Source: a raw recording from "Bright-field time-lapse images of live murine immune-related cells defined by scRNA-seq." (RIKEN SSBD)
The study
Single live mouse cells were filmed without labels, then isolated by an automated cell picker and profiled by single-cell RNA sequencing, which gave each cell its type. One set covers three cell lines (T cell, leukemia, hematopoietic progenitor); the other covers primary peripheral blood mononuclear cells (CD4+ T, CD8+ T and B cells).

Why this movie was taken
It is one of many single-cell recordings collected to pair bright-field time-lapse images with a sequencing-defined type; it was not chosen for any event. It shows one primary blood B cell; any other cell in view would be of unknown type. No treatment, stimulus or control is recorded; medium, temperature and substrate are unknown. Greyscale transmitted light, Nikon Ti2-E inverted microscope, 20x objective, one focal plane; brightness is optical contrast that depends on focus, not a reporter. 30 frames, 1 min apart, 0 to 29 min. The field is a 32 x 32 µm crop, enlarged 4x (0.08 µm per pixel as shown) with fixed contrast; no frames dropped or averaged. The crop appears to be re-centred on the cell in each frame (inferred), so travel cannot be read.

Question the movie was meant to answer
What do the shape, size, outline and internal texture of this B cell look like over 29 min, and do they change or stay the same?

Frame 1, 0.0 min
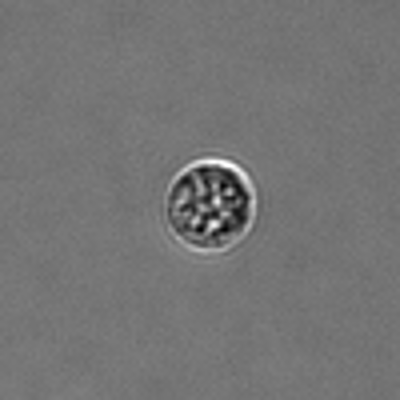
The cell is a primary mouse B lymphocyte sitting round and unpolarised, the form expected of a circulating B cell that is neither crawling nor spreading. It measures roughly 7 to 7.5 µm across, which fits a small resting lymphocyte better than an activated blast, although size alone cannot prove quiescence.

In such cells generally, a nucleus packed with condensed chromatin fills most of the volume, leaving a thin shell of cytoplasm with a few mitochondria and other organelles. Cortical actin under tension, linked to the membrane by ezrin-family proteins, keeps the surface rounded. Chemokine or antigen-receptor signalling can remodel that cortex within minutes, producing a leading edge and uropod or a spread contact.

Here the outline is smooth and closed, with no visible protrusion, tail or bleb, so the cortex appears to be holding evenly. The coarse interior mottling probably combines clumped chromatin with overlying organelles; without a label, no clear nuclear boundary separates them. The brighter rim on one side may be optical rather than a cortical specialisation.

With no recorded stimulus, the next 29 minutes test whether this cell keeps its shape and size, and how far its contents rearrange, before sequencing gives its identity.

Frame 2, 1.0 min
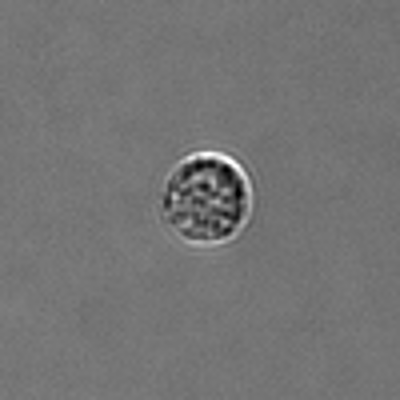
The B cell keeps its round, closed form and its 7 to 7.5 µm width while the pattern inside it is almost completely replaced within a minute. The cortex therefore still appears to hold tension evenly, with no clear protrusion, bleb or uropod and no sign of swelling.

The bright central spots have gone, and a finer mottle lies inside a darker peripheral band, so individual structures cannot be matched between frames. Condensed chromatin generally shifts only a fraction of a micrometre in a minute, so wholesale nuclear reorganisation is unlikely. A loosely attached cell probably rolled and presented another face, or motors carried mitochondria and vesicles through the thin cytoplasm; a small focus change could also contribute. One-minute sampling cannot separate these.

The brighter rim stays on the same side although the contents changed, which strengthens the earlier view that it is optical rather than a cortical specialisation.

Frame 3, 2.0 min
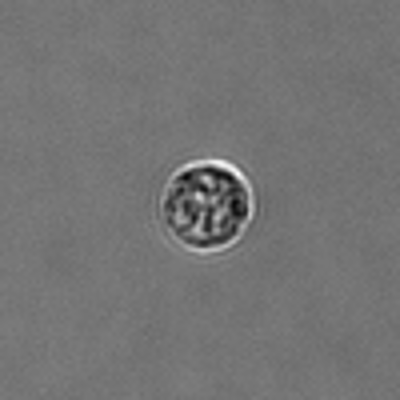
The B cell is still resting in its round form while its contents rearrange again, so the turnover in the previous minute was not a one-off. Its width stays near 7.5 µm and no protrusion or tail forms, which suggests that the actin cortex keeps balancing membrane tension against internal pressure without polarising. A faint kink in the rim on one flank is too small to call a bleb or ruffle.

Inside, the fine mottle gives way to coarser, partly elongated patches, with brighter spots near the middle. Small turns of a loosely held cell, moving organelles over a fairly stable nucleus, or a slight focus change could each do this, and no consistent direction of rotation can be traced. The dark band beneath the rim remains strongest on much the same side as the bright arc, so it too is probably largely an edge effect rather than a cap of cytoplasm.

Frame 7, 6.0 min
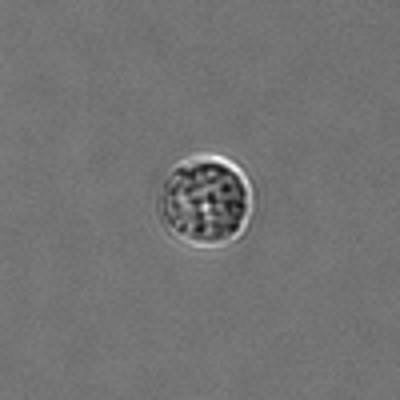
The B cell stays round and unpolarised while its contents keep rearranging, so surface stability and internal motion now coexist across six one-minute intervals. Its width remains about 7 to 7.5 µm, and the small kink in the rim is gone a minute after it appeared, so it was not the start of a bleb or ruffle. The cortex probably still holds even tension, with no visible sign of polarising.

The interior mottle turns over in most minutes without settling or drifting one way. A dark spot off-centre, near the brighter rim, can be followed from 4 to 6 min with steps of about half a micrometre. The rest of the mottle gives that match little support: between 5 and 6 min it is no more alike than in frames taken many minutes apart, so the spot may be a chance resemblance and cannot show that the nucleus stayed put. No simple turn in the plane of view restores the pattern either, which leaves out-of-plane rolling, organelle movement or a focus shift. The rim opposite the bright arc is fainter at 5 and 6 min, so slight tilt or defocus could still contribute.

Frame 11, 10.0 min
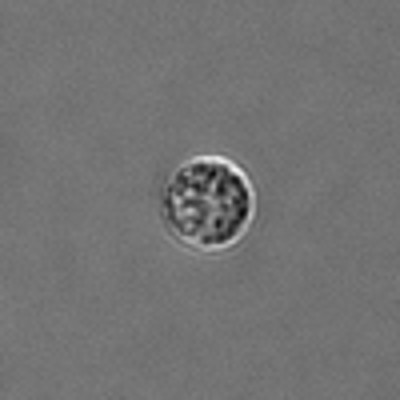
The B cell holds its rounded, unpolarised state through ten minutes, while its contents go on rearranging without visible net progress. Its width stays about 7 to 7.5 µm, with no protrusion, tail or swelling, so cortical tension and cell volume are probably both being maintained. In other work lymphocytes can polarise within minutes of a chemokine signal; nothing here suggests this cell is responding to one.

At 7 and 8 min the flank opposite the bright rim turns dark at its edge, with pale patches or a short pale arc just inside, while the bright rim itself weakens; by 9 and 10 min the rim has recovered. A change that spans both flanks and reverses within two or three minutes fits a brief shift in the cell's height or the focus better than remodelling of the cortex.

At 8 min another pale curved band, roughly 2 µm long, runs just inside the rim and parallel to it, and cannot be found there a minute later. It could be an elongated mitochondrion or the cleft between nucleus and cortex, but coming with the other edge changes it is more likely a focus fringe.

The dark spot tentatively followed from 4 to 6 min has no convincing match at 7 min. Small turns of the whole cell and organelle movement over a stable nucleus both remain open.

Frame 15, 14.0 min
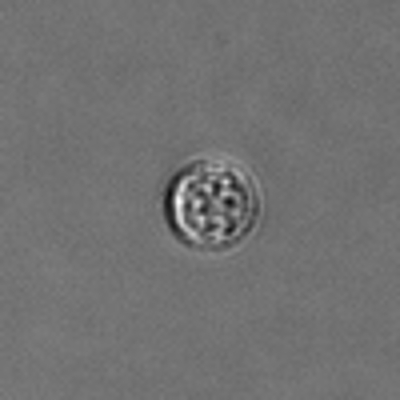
The B cell is still round and unpolarised, but between 13 and 14 min the optical section through it probably changed more than the cell itself. The bright rim that marked one flank from the start had already dimmed at 12 min; it now mostly fades within one minute, while the edge of the opposite flank, already slightly dark, becomes a strong dark crescent with a bright arc inside it. The same side of the cell stays the brighter one throughout; the whole edge has dropped from mostly brighter to mostly darker than the medium. That fits a change in height relative to focus: the loosely held cell lifted or settled, or the focal plane drifted. A real cortical cap would have had to change all round the cell at once. Another round B cell from this collection and the cell beside it are bright on the same side, which further supports reading the rim as optical.

The inner arc partly encloses a mottled core about 5.5 to 6 µm across. It could trace the edge of the nucleus beneath a thin cytoplasmic shell, but a defocus fringe would look similar, so the crescent is not evidence of a cytoplasmic cap or early polarity.

Width stays near 7 to 7.5 µm, without protrusion or blebs. Some of the mottle seems to carry over from 10 to 12 min, but from 12 to 14 min it is replaced, partly perhaps by the focal change.

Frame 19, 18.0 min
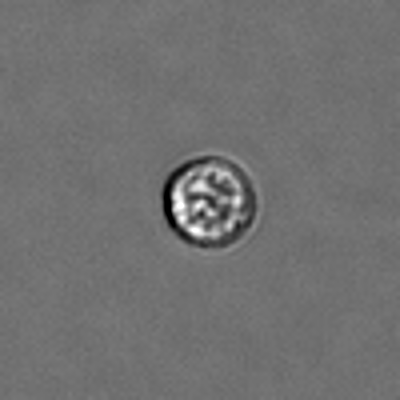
The B cell comes through this interval still round and unpolarised, about 7 to 7.5 µm wide, so its cortex and volume both appear to be holding. At 15 min one flank shows a shallow inward kink. It is not evident a minute later and no protrusion follows, so it gives no evidence of cortical contraction or the start of a uropod.

From 15 to 16 min part of the interior keeps its layout: several bright and dark spots can be matched within about 0.5 µm, although the edge contrast weakens in the same minute. If these are the same structures, the cell hardly rolled, and the edge can change without a turn. By 17 min most of that layout is lost.

At 17 min a ring with a dark centre, roughly 2 to 3 µm across, lies near the flank that had kinked, but by 18 min it is gone. A vesicle or vacuole is possible, though the diffraction rings of an out-of-focus granule would look similar.

The dark crescent and inner arc weaken at 16 and 17 min, with a short bright rim back on its old flank at 16 min, and return at 18 min as a dark band around a brighter interior. The nucleus is unlikely to change its boundary back and forth so fast, so this weakens my earlier suggestion that the arc traced its edge. Shifting cell height or focus is likelier, and it probably adds to the apparent turnover of chromatin and organelles.

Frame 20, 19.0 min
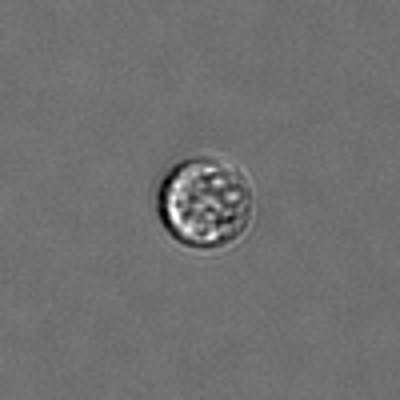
The B cell stays round and unpolarised at about 7.5 µm, so the cortex still appears to hold its shape while the view of its interior changes once more. The nearly complete dark band of 18 min is now a one-sided crescent, on the same flank as before, and the opposite rim has faded. The smooth outline there remains closed, so this looks more like a small tilt or height change than a cortex thinning on one side.

The elongated dark patches inside have given way to finer mottle with a few rounded bright spots, about 1 µm across, toward the faint rim. Mouse nuclei typically contain compact heterochromatin clusters (chromocentres) of about this size, but vesicles or other organelles could look alike. Chromocentres normally persist for many minutes, so if these are chromocentres, a turn of the cell or a focal shift probably brought them into view, rather than new condensation.

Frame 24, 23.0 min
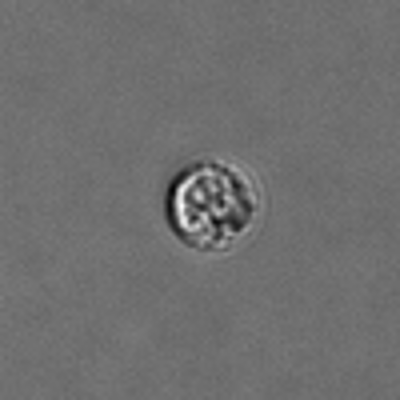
The B cell is still holding its round, unpolarised form at about 7.5 µm, while its contents keep changing beneath a steadier edge. The dark crescent and its inner bright arc stay on the same flank from 19 to 23 min, and overall edge contrast is nearly constant to 22 min, so height and focus probably varied less than before.

The interior seems steadier too, though not still. More of the pattern survives from 20 to 21 min than chance resemblance would give, and a bright spot about 1 µm across beside the inner arc, faint at 20 min and clear at 21 min, has a match at nearly the same place at 23 min. It cannot be found there at 22 min, so the match is tentative; if it is one structure, the cell did not roll far and the finer texture around it was moving or passing through focus.

The rounded spots of 19 min cannot be matched at 20 min, giving no support to reading them as chromocentres. A bright band about 2 µm long, from the centre toward the faint rim, appears at 22 min and is gone at 23 min, when a dark patch lies opposite the crescent, reaching inward. That patch could be organelle-rich cytoplasm beside an off-centre or indented nucleus, as lymphocytes often have, but one frame cannot establish this. The outline there does not protrude, so it is not evidence of polarisation.

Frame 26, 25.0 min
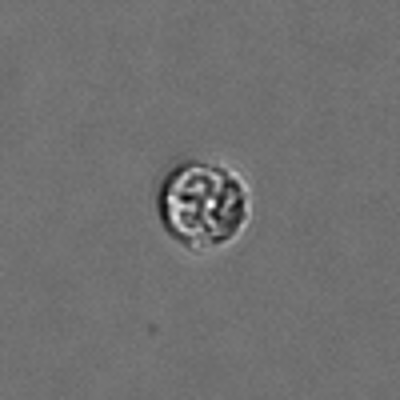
The B cell stays round and unpolarised at about 7 to 7.5 µm, and between 23 and 24 min its interior holds its pattern better than in almost any other minute so far. The bright spot about 1 µm across beside the inner arc moves only about 0.2 to 0.3 µm, and the flank opposite the crescent keeps a dark patch, although that patch breaks up and its darkest part shifts, while the finer texture changes. If the spot is one structure, the cell rolled little in that minute, which favours small organelles moving, or a slight focus shift, over a fairly stable nucleus. By 25 min darkness still fills much the same flank, but the nearest strong bright spot lies centrally and can be matched only by a jump of over 1 µm, so the test goes no further.

The edge shifts again at 25 min: a moderately bright rim returns on the flank opposite the crescent, as cell height or focus would produce.

In the same frame a pale bump about 1 µm wide marks the margin at the end of the crescent, where the edge was slightly kinked at 24 min. A small bleb or membrane fold is possible, showing brief local slack in the cortex, but because the edge contrast changes in that minute, an edge effect remains plausible.

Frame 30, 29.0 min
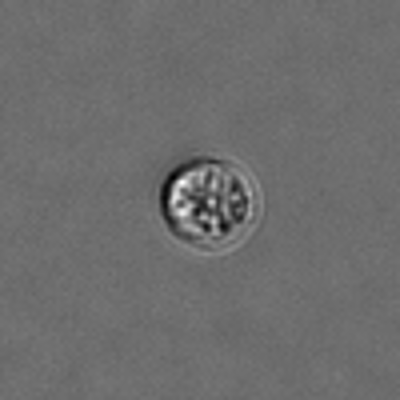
The B cell ends the recording as it began, round, unpolarised and about 7 to 7.5 µm wide, so its cortex and volume appear to have held for 29 minutes. The pale bump of 25 min is gone by 26 min, and a similar patch at the crescent's other end at 27 min is gone by 28 min. With no growth or lasting protrusion, neither is good evidence of a bleb. The thin outer ring at 29 min is probably diffraction rather than swelling.

At 28 min the crescent weakens and a bright rim returns on the opposite flank, only for the crescent to strengthen again at 29 min. Edge contrast that goes back and forth within a minute fits small changes in cell height or focus, not a lasting change of the cortex.

The contents still change every minute. A dark central spot about 1 µm across at 27 min may reappear smaller and off-centre at 28 min, but has no clear match at 29 min. The flank opposite the crescent stays darker while its fine pattern changes, so optical shading now seems at least as likely as the organelle-rich cytoplasm I suggested.

Overall, this fits a resting lymphocyte, though shape cannot prove quiescence. Out-of-plane turns, organelle movement and focus shifts remain unseparated.

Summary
A circulating B cell keeps its round form by balancing tension in its actin cortex against internal pressure; in resting lymphocytes active ezrin-family proteins help hold that tension and symmetry, and chemoattractants break it [PMC7073024]. In such cells generally, a large, condensed nucleus fills most of the volume beneath a thin shell of cytoplasm. This cell showed no sign of polarising: from 0 to 29 min it stayed round and about 7 to 7.5 µm wide, without lasting protrusion, spreading or division. Small marks at its margin at 2, 15, 25 and 27 min were short-lived, and none grew into a convincing bleb or uropod.

Its visible contents changed in most minutes, with no net direction, although part of the pattern seemed to survive in a few, most clearly at 15 to 16 and 23 to 24 min. Condensed chromatin is unlikely to reorganise so fast, and no simple turn in the plane of view restores the pattern, so out-of-plane rolling, organelle movement and focus shifts are likelier, alone or together. Between 13 and 14 min the edge went from mostly brighter to mostly darker than the medium around an intact outline, after brief dips at 7 and 12 min and with partial returns at 16, 25 and 28 min. Cell height or focus probably explains this. The cell fits a resting lymphocyte, but shape cannot prove quiescence.

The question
The movie answers this partly. The B cell's shape and size are clear: it has a closed, nearly circular outline about 7 to 7.5 µm wide at 0, 6, 14, 23 and 29 min, with no sustained change. Its internal texture is mottled throughout, but the arrangement differs in most frames. The edge also changes, from a bright rim on one flank (0 and 6 min) to a dark crescent on the opposite flank (14, 23 and 29 min), probably for optical reasons. What remains unanswered is how much of the texture change is real internal movement, because one unlabelled plane sampled each minute cannot separate this from rolling or focus. Nor is this cell typical of every blood B cell: in the same collection one other B cell stays round, while two put out tails or small protrusions.

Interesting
First, the B cell's contents are largely replaced within a minute beneath a stable outline. It may be rolling freely, or motors may be moving organelles around a stable nucleus; the few minutes in which spots keep their places favour a cell that sometimes rolls little. I am confident that the pattern changes, but not of the cause. Labelling DNA and mitochondria and imaging z-stacks every few seconds would separate these; fixed cells would show the contribution of focus and passive motion.

Second, the edge contrast drops at 13 to 14 min and stays mostly dark. The cell may have settled, lifted or tilted, perhaps through altered attachment. Focus or illumination drift now seems more likely, because another round B cell, from a different plate, also loses much of its bright rim over its 29 min while the brighter side shifts in the same sense. Fixed beads beside the cell and interference reflection imaging of its contact would tell.

Third, faint kinks and pale bumps appear at the margin and vanish within a minute or so. They could be brief slackening of the cortex or membrane folds; my confidence is low, since edge optics could mimic them. Fast imaging of membrane and F-actin labels, with and without myosin II inhibition, would test this.

